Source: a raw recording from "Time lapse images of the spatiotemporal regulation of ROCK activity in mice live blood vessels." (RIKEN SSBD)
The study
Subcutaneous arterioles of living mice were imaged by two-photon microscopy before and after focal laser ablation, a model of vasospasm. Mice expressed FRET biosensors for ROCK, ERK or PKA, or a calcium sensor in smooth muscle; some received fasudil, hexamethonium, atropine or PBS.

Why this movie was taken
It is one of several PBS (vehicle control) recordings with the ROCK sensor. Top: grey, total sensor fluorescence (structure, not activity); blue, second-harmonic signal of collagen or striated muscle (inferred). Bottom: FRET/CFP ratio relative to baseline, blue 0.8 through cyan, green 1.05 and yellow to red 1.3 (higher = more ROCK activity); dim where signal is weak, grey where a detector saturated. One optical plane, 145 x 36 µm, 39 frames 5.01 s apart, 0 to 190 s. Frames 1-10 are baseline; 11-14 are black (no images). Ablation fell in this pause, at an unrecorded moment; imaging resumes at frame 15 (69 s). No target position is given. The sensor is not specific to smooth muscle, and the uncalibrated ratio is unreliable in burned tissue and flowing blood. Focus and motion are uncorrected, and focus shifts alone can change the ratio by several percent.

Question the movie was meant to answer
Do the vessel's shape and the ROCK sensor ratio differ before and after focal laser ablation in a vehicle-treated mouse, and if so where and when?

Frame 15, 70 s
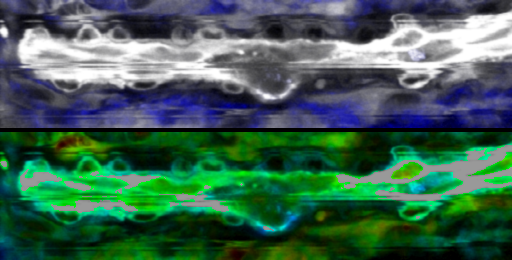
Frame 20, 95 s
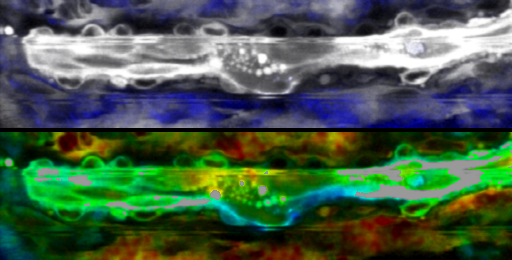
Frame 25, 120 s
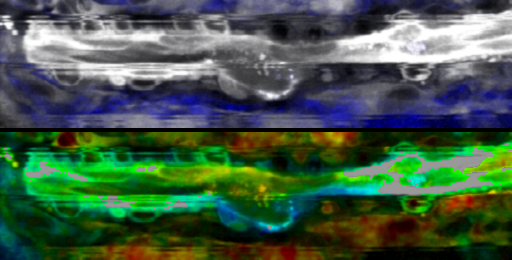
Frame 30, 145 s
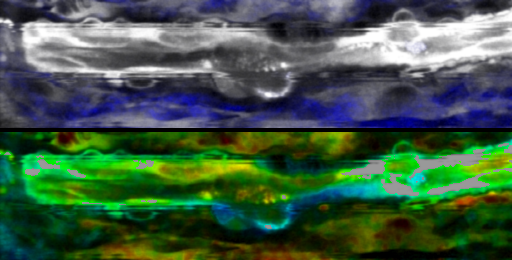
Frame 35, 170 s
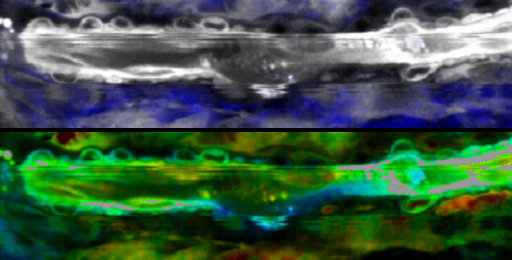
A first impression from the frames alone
A second possible damage site, with new second-harmonic-channel signal, inside the segment that never reopens. Seen: a speckled patch in the second-harmonic channel is present at 70 s, absent throughout baseline, and stays to the end. The vessel there reads low and remains closed, whereas the closed-end side reopens. Inference: the patch could be burned material or a clot that emits broadly, so the pouch may not be the only injury, or even the actual laser target. This could explain one-sided reopening without unequal muscle physiology. Its depth and composition are unknown.

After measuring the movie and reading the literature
Bright speck appears beyond the laser wound
After a laser wounded a small artery in a living mouse, a speck about 5 µm across that looked like the altered material at the wound was seen about 43 µm along the still-narrowed vessel, in one movie of the four that could show it, and what it is, or whether it affects the vessel, remains untested.

Three things could not be tested here: where the laser was aimed in this movie, what the unprocessed detectors recorded, and what lies above and below the plane. The cause and composition of the patch are therefore inferred.

Seen: after the pause the arteriole collapses and a pouch bulges at mid-field. A speckled patch, about 5-6 µm across and 43 µm from the pouch centre, is absent in 10 of 10 baseline frames and present in 25 of 25 later ones. It is one object in one vessel; 0 of 3 other PBS movies show one.

Could processing produce it? Spatial smoothing blurs its edges and fixed contrast clips bright wall, so similar patches could be hidden and 'only one' is not established. Bleed-through is unlikely, since equally bright pixels have almost no excess. No averaging over time was used in this movie, and the file is complete. The single plane matters most: at baseline it crossed open lumen and later it cut wall, so the patch may have existed out of plane.

What is it? It resembles lesion material: bright, with second-harmonic-channel excess and a low ratio in 26 of 26 patch blobs, 62% of pouch-zone blobs and 13% elsewhere. Two measurements weaken this. In 200616_08, collagen over the wall gave the same signature in 78% of blobs before any laser. And the patch's excess fades while the pouch rim's is steady. Laser-altered material leads at about half; a trapped blood cell or clot, or a wall structure brought into view, shares most of the rest.

Was the patch the target? Probably not. In 2 of 2 movies with saved targets the bulge peak lies 2-3 µm from it, and in 3 of 3 other PBS movies the lesion is near mid-field. The pouch fits (52% across); the patch (82%) does not. A second shot is possible, but no bulge forms there, and the ring around it has a near-normal ratio (0.99-1.06).

Does it explain closure? Not supported. The right side stays narrow while the left partly widens, but narrowing begins at the pouch neck, which also has the lowest ratio. Target-verified 191212_5b reopens first on one side, as does 200129_8f, though without a second-harmonic channel a hidden patch cannot be excluded.

That irradiated tissue becomes fluorescent is known (PMC4208781). What is left is a distant lesion-like patch in one movie. The source paper was not found. The saved target, raw channels and a depth stack would decide.

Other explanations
(1) Second laser injury, ~22%. For: lesion-like signal; more than one shot is possible in an unrecorded pause. Against: no bulge or gap at the patch; ring ratio 0.99-1.06; 0 of 3 sister movies have one; pause is the usual length.
(2) Displaced lesion fragment, ~28%. For: lesion-like signal, compact, in a pocket that may be residual lumen. Against: no transport seen, already there in the first post-pause frame, flow direction unknown, pocket could be a cell or nucleus.
(3) Trapped granular leukocyte or small platelet clot, ~23%. For: 5-6.5 µm, edged, granular, nearly stationary. Against: blood-borne streaks and slow cells show mean excess only 0.1-2.4; weak evidence, as some streaks are near saturation and most are probably red cells.
(4) Pre-existing wall structure (elastin, collagen over wall, an autofluorescent cell) brought into plane, ~22%. For: the baseline plane crosses open lumen, the later plane cuts wall; collagen over wall in 200616_08 gave the same low-ratio signature before any laser. Against: isolated and compact; free collagen here is dim (grey ~35) with ratio 1.03-1.16; baseline blobs in this movie rarely show it (5% of 22).
(5) Processing or display, ~5% (see full report).

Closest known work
Nearest: PMC4208781 (opened by passages). Same: multiphoton irradiation makes damaged tissue fluoresce, in vivo and ex vivo, in several tissues. Differs: repeated picosecond scanning at 781 nm, fluorescence recorded at 500-550 nm, no constricted arteriole. What is left as new is only a compact lesion-like patch 43 µm from the wound, in one vessel.
PMC11406265 (opened by passages): two-photon capillary injury with microbleeds, upstream constriction and possible autofluorescence at the injury site; no remote patch in the passages read.
PMC8395146 (opened by passages): arteriolar microvasospasm and infrequent leukocyte plugging of capillaries after haemorrhage; relevant to rival 3, no laser wound.
PMC5974075 (opened by passages): label-free imaging of leukocytes arresting in vessels; 1110 nm excitation and third-harmonic contrast.
PMC7383902 (opened by passages): biosensor review; the words searched gave only cancer-related ROCK passages.
PMC4188025, PMC4196583 (not opened): arteriole biosensor imaging; abstract openings mention no laser lesion.

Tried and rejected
Bleed-through from bright vessel: rejected, equally bright pixels show excess 1-2. Visible at baseline: none in 10 of 10 frames, but an out-of-plane one is not excluded. Free collagen: disfavoured; collagen overlying wall is not rejected (200616_08 baseline). Pouch not the target: disfavoured. Patch as centre of a low-ratio wall zone: rejected, the zone is at the neck. Lumen-brightness kymograph for reopening: unusable, fixed bands include tissue outside the vessel and debris; the width measure fails at the neck. An earlier lesion-zone test found the 200707_02 dome ratio equal to its ring (1.00), while the blob-wise test gave -0.09, so that movie is box-dependent. Ratios are read back from hue and are approximate.

